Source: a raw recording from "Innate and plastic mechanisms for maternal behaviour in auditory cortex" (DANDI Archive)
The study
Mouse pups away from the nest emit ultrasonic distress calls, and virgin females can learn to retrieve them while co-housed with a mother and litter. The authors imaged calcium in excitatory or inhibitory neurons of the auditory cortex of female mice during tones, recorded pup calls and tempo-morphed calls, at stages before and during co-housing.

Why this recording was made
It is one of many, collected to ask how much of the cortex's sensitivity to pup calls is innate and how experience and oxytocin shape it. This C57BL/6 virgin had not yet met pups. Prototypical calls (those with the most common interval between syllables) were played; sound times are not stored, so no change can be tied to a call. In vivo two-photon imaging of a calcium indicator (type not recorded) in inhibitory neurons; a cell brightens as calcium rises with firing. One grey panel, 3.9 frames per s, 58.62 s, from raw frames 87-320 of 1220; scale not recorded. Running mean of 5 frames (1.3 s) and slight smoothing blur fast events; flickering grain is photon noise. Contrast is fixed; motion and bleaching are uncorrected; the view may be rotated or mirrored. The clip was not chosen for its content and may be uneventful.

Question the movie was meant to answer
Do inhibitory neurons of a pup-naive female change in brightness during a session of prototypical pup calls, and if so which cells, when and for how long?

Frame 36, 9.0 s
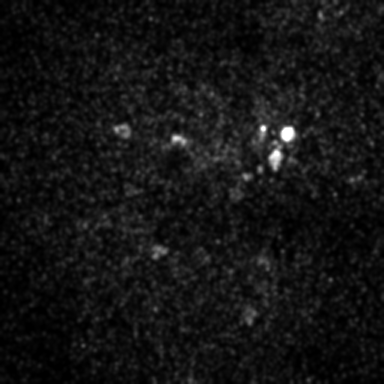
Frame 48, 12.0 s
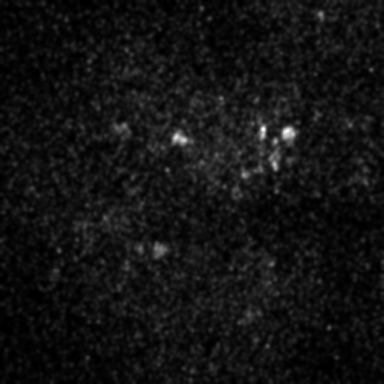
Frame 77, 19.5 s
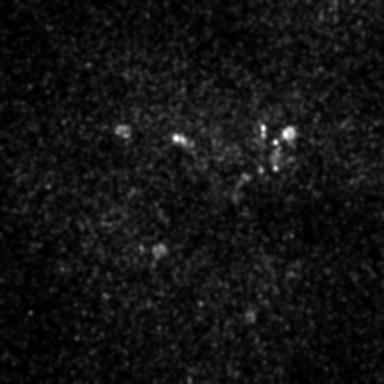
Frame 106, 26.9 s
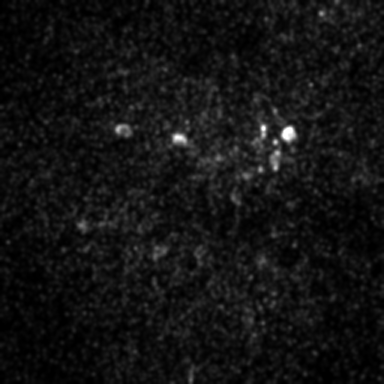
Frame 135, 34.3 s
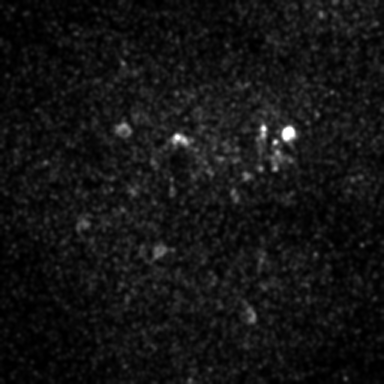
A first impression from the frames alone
One-way coincidence: spindle-shaped cell bouts occur only while the compact soma is bright. Seen: the spindle-shaped cell fills strongly near 9-10, 40.2, 53.5-53.8 and 58 s, each time beside a full, bright compact soma. The compact soma also reaches a full disc near 21.8, 31.7, 35 and 48.4 s with the spindle-shaped body only faint or partly filled. Inference: a shared excitatory drive, with a higher threshold in the spindle-shaped cell, would give this nesting. Electrical coupling or a favourable focal depth are alternatives. The 48.4 s case is weak because the tissue was moving. Four events are few, and the compact soma is bright for much of the clip, so chance overlap is not negligible.

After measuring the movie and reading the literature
Two neighbouring inhibitory cells brighten together, unequally often
In one mouse's auditory cortex, all six strong brightenings of one inhibitory cell (four in this clip, two in a later recording) overlapped bright periods of a neighbouring inhibitory cell that was also often bright alone; why they are linked is not known.

Two tests the cause needs could not be run: sound times are not stored, and only about a fifth of the 1220 raw frames is in each clip. The mechanism therefore stays inference.

What is seen is a pairing. A spindle-shaped inhibitory cell has four strong bouts in this clip, near 9, 40, 54 and 58 s, 3.2-3.7 times its median, and 4 of 4 come while a neighbouring compact cell is bright. The reverse fails: 7 of 10 bright compact episodes leave the spindle cell dim, which also rules out light spilling between them.

In a recording of the same mouse 24 h after its first retrieval, both cells lie where the field match predicts, and 2 of 2 strong bouts overlap compact-high periods. The traces correlate at 0.52 and 0.54, beyond surrogates. Pooling six bouts, no surrogate in 2000 did as well; using only four in still tissue, p is 0.003 or less. I set those thresholds after seeing the data.

Several measurements weaken a strict rule. The two still bouts of this clip alone are not significant. The compact cell falls to its 42nd percentile in mid-bout in the second recording, and a weak spindle rise at 33 s there comes with a dim compact cell. In the main clip the correlation outside bouts is 0.37, p = 0.075. Bouts three and four border on movement, and the compact cell clips at its peaks.

Processing is unlikely to have made the link: keeping one frame per averaging window leaves r near 0.5. Smoothing does blur which cell leads. Excerpting matters more; bouts with a dim compact cell may lie in frames I cannot see. Axial motion was judged only from beads and other cells.

Shared excitation reaching cells of unequal responsiveness is the simplest account, at about even odds. A distant cell correlates with both, and removing it lowers the pair's partial correlation from 0.50 to 0.33. But that cell follows clearly only in the first two bouts, and other sites do not follow, so the drive is not shown to be field-wide and a pair-specific link remains possible.

The nearest paper I opened reports interneuron pairs synchronised at about 0.5 in visual cortex, with cell types differing in coupling. What is left as new is one identified pair with unequal participation in two recordings of one mouse. The source paper could not be read.

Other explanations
1. Direct coupling (gap junction) or another pair-specific input: about 17%. For: neighbours, zero lag, partial r 0.33 left after removing the ring, few other sites follow. Against: the distant compact-ring pair is as strong (0.54). Time resolution is far too coarse to test coupling.

2. Chance overlap: about 12%. For: compact exceeds 900 in 57% of frames; the two still bouts of this clip alone are not significant; post-hoc thresholds; 2-20% of pairs per movie reach r 0.5. Against: repeat and pooled test.

3. Focus or movement: about 10%. For: movement at 45-53 and 56-58 s. Against: bouts 1-2 and both rec_15981009 bouts occur in largely still tissue; beads and crescent do not follow; partial r 0.50. Axial motion was not measured directly.

4. Optical crosstalk or one cell seen twice: about 3%. Against: seven compact-only episodes.

5. Specific circuit order, such as disinhibition: about 8%, untested.

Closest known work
Nearest: PMC6557841 (opened). Two-photon imaging in mouse visual cortex; PV and VIP interneurons are highly synchronised within type (PV median pair correlation 0.53), SST cells split into coupled and uncoupled types. Same: interneuron co-fluctuation of about r 0.5, with cells differing in how strongly they follow. Differs: visual cortex, typed cells, no ordered pair followed between sessions. What is left as new: only the unequal participation of one identified auditory-cortex pair, seen in two recordings.

PMC9279161 (opened): correlated spontaneous activity and graded state modulation of V1 inhibitory subtypes. Differs: visual cortex, population averages.

PMC4987578 (opened): electrical coupling promotes synchronous firing of layer 1 interneurons. Differs: paired recordings, millisecond scale, developing cortex.

PMC8387235 (opened): pup-call responses in virgin auditory cortex grow during co-housing. Differs: no interneuron pairs.

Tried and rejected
Optical spill: rejected by compact-only episodes. Pure depth artefact: made unlikely by regression and still-tissue bouts. A consistent leader: spindle half-rise is slightly earlier in three bouts and compact in one, within the blur and affected by clipping. Temporal averaging as the source: keeping one frame per averaging window still gives r 0.49-0.53 (n = 46) and 0.48-0.62 (n about 33). A unique pair: rejected; median pair r in five movies is -0.02 to 0.11, 2-20% of pairs reach 0.5, and compact-ring is 0.54. Field-wide drive: not supported. Call rhythm: no shared period (4.5, 11.8, 29.4 s here; 9.7 s in rec_15981009). A check failed on syntax and was repeated as a check. Earlier wording 'four-fold' is corrected to 3.2-3.7 times the median.

